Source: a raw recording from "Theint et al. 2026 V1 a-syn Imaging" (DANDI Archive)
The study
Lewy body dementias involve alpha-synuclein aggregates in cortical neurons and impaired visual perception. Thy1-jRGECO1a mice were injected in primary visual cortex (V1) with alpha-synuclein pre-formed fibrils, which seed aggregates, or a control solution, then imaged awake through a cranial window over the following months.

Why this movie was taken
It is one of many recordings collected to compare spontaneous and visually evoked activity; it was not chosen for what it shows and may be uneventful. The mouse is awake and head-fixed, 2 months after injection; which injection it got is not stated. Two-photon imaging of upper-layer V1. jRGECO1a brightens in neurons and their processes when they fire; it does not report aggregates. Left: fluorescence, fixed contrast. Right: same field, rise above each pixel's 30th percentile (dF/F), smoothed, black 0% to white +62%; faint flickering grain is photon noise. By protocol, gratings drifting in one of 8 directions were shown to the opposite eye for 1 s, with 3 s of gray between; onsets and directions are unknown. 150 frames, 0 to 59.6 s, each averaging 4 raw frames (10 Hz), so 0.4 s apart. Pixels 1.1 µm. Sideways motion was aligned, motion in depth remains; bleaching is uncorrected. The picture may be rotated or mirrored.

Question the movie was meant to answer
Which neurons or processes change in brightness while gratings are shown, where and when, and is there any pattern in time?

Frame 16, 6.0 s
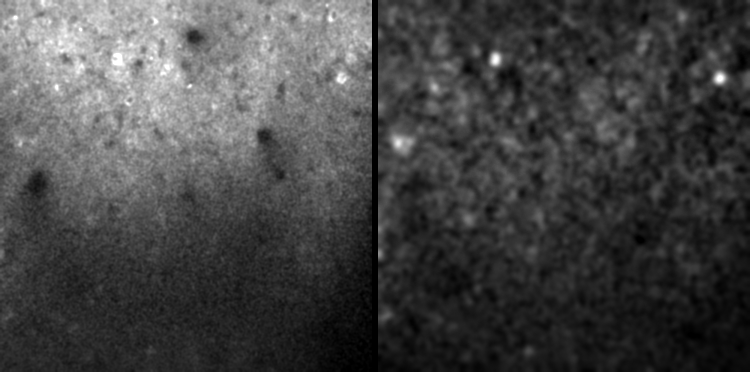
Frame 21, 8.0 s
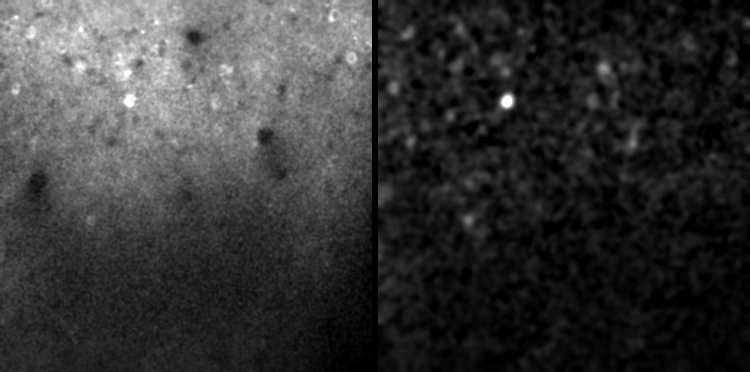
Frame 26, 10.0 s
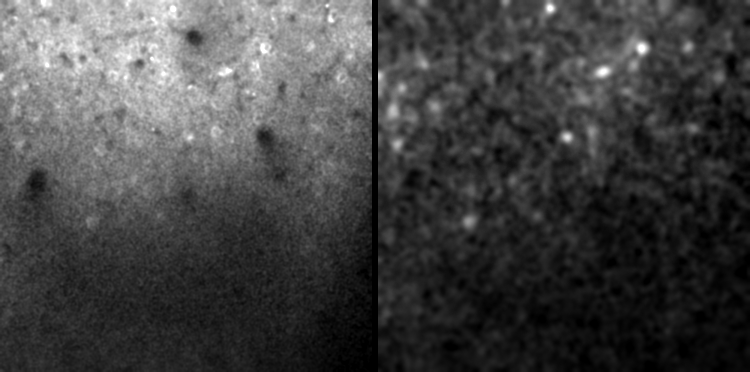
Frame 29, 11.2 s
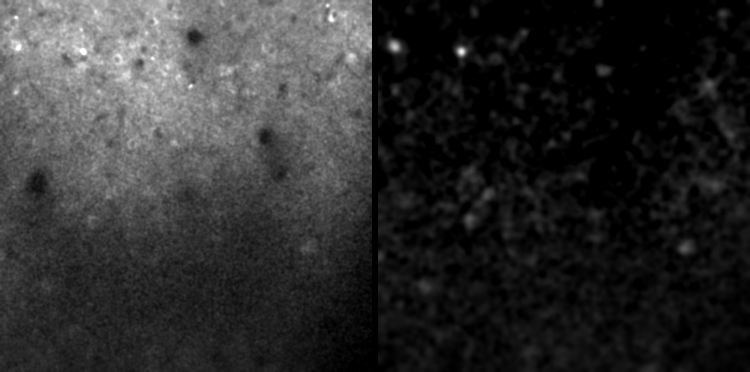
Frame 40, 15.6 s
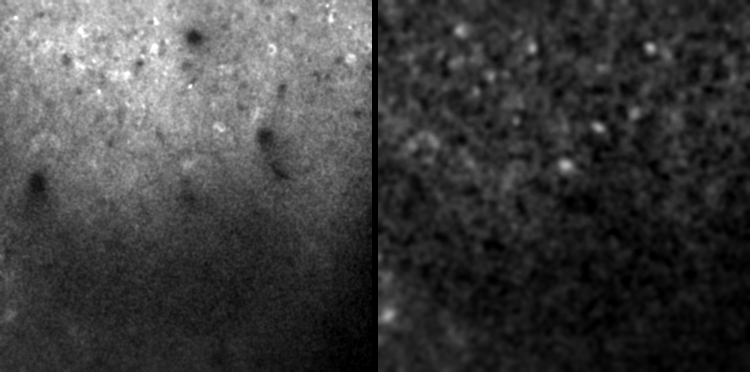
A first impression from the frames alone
Many strong single-cell bursts fall at a second, late phase of the 4 s cycle, about 1.2-1.6 s after the neuropil crest. Seen: the neuropil crests near 2.0-2.4 s of each 4 s cycle, but many single-cell events fall near 3.2-3.6 s. Examples are 3.2 s (neighbour), 7.6-8.0, 31.2 and 59.2 s (leader), 15.2 and 55.2 s (modest signals at the leader's position), 11.2 s (two scattered cells), 19.2 and 47.2 s (pair), 39.2-39.6 and 47.6 s (third neighbour), and 47.2, 51.6 and 55.2 s (edge neuron, spaced 4.4 and 3.6 s). Many occur while neuropil is falling or low, although 19.2 s is inside a shared rise. The summary says the leader and the pair do not keep the 4 s time; they may partly keep it at a different phase. Established: some visual neurons respond to stimulus offset. Inference: these could be offset responses, rebound from inhibition, or somatic output lagging input to the neuropil. Against it, cells also fire at 4.4, 20.8, 36.8, 41.2 and 44.0 s, and I chose the events after seeing them.

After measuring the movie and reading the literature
Late neuron bursts: few cells, no general rhythm
In a mouse viewing moving stripes, most rhythmic neurons in visual cortex brighten with the surrounding tissue; a handful tend to brighten about a second later, but this rests on one minute, depends on how background is removed, and may be chance.

What speaks against a firm answer comes first. Grating times are not in the file, so offset, rebound or lag cannot be tested, and the source paper could not be opened.

The tissue does follow the 4 s stimulus cycle, cresting at 2.0-2.4 s, and so do many neurons: with half of the surrounding brightness subtracted, 34 of 35 locked cells prefer 2.0-2.8 s. Across 636 blindly detected events the main peak is 2.4 s and the share at 3.2-3.6 s is 0.190, against 0.200 by shuffling. A second phase shared by neurons generally is therefore not supported; 30 added late events would have shown.

The cells named by the reader are real and do fire late: 16 of 29 onsets at half subtraction, none at the crest. They were chosen after the fact; the other cells give 53 of 272, which is chance, and the other cells of the same area 10 of 47. Choosing the best six cells for any phase gives 0.35-0.88.

Some measurements go the other way. With full subtraction, 58 of 207 onsets are late (p=0.018) and 8 of 39 locked cells prefer that time. When late cells are chosen on alternate cycles and tested on the rest, 16 of 40 onsets are late at half subtraction (p=0.012; 0.11 allowing for any window) and 30 of 61 at full (no shuffle reached it), and this holds without the named cells. Raw brightness gives only 4 of 15. Full subtraction looks appropriate, since somata follow the surround with slope 1.03, so I withdraw subtraction artefact as the main cause. A stricter simulation, with events moved in time within each cell, weakens the held-out result to p=0.07-0.10 at full and 0.17-0.25 at half. The spontaneous movie reaches 17 of 42 in another window with no gratings, and none of the five other movies has the late excess.

I conclude that the 'many bursts' claim is mostly selection (about 60%), with a real minority of late cells, the edge neuron first, at about 30%. Fifteen cycles are too few to settle it; the full recording with grating times would. The nearest paper opened, PMC5519560, reports reliable neuropil beside variable somata and false delays after strong correction. Offset responses are established in vision, so even a confirmed minority would be of modest interest.

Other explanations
1) A real minority of late cells (edge neuron first): about 30%. For: held-out cycles, 16/40 and 30/61; edge fold p=0.042 half, 0.011 full. Against: raw 4/15; edge p=0.109 raw; leader 0.09-0.71, neighbour 0.06-0.25, third 0.36-0.65, pair 0.42-0.86; a stricter null, each cell's events shifted in time with its neuropil restored, gives held-out p=0.17-0.25 half and 0.07-0.10 full (that null keeps each cell's own 4 s regularity, so it is conservative for locking).
2) Background subtraction artefact as the main cause: about 7%; see above.
3) General second phase, or soma output lagging neuropil in most cells: under 3%; locked cells peak within 0.8 s of the crest.
4) Depth motion: not measured; inferred unlikely for single-soma flashes.
Offset, rebound and lag cannot be told apart here: grating times are absent. None was tested.

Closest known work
Nearest opened: PMC5519560 (keyword passages). Same: drifting gratings, layer 2/3 of mouse V1, neuropil more reliable than somata; correction S=0.8 produced delayed, non-physiological peaks. Differs: other indicators, known stimulus times, no alpha-synuclein. Left as new: at most a few cells with late timing, unproven.
PMC8643497 (keyword passages): cortical activity after alpha-synuclein seeding; the passages concern whisking and spontaneous activity, no grating phase.
PMC7237886 (opened, no match for offset): V1 layer 2/3 before, during and after a stimulus.
PMC2441438 (ferret OFF responses) and PMC11039481 (delayed V1 illusion responses): openings seen only. Visual offset responses are established knowledge; I opened no paper that measures them with this protocol.

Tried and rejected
Needed tests. Run: blind events with per-cell shifts and common cycle rotation; fold at other periods, 29 cells at p<=0.01 at 4.0 s against 0-2; three subtraction levels; leave-out of named cells and injected late events; held-out cycles; silent-soma and shifted-event simulations; spontaneous and four grating movies. Not possible: alignment to true grating onset, offset and direction (not in file); the full 150 s recording.
A whole-train circular shift was not used, as a 4 s fold is unchanged by it except for rotation.
Excerpting and averaging: 60 s of 150 s gives only 15 cycles, so chance in few events can produce the minority result. Four-frame averaging limits timing to 0.4 s; it blurs, and I infer it cannot move events by 1.2 s. Rigid alignment leaves depth motion. The dF/F panel clips at zero and has a moving background, which could favour flashes at low neuropil (inferred). I measured on the left panel, 8-bit and gamma-corrected back.
First filter: 8 of 40 cells at p<=0.05 prefer 3.2-3.6 s, one of 35 at half subtraction.
Recording-clock crest is 1.9 s here, 3.9-0.5 s in four others: start delay unknown, so no onset or offset assigned.

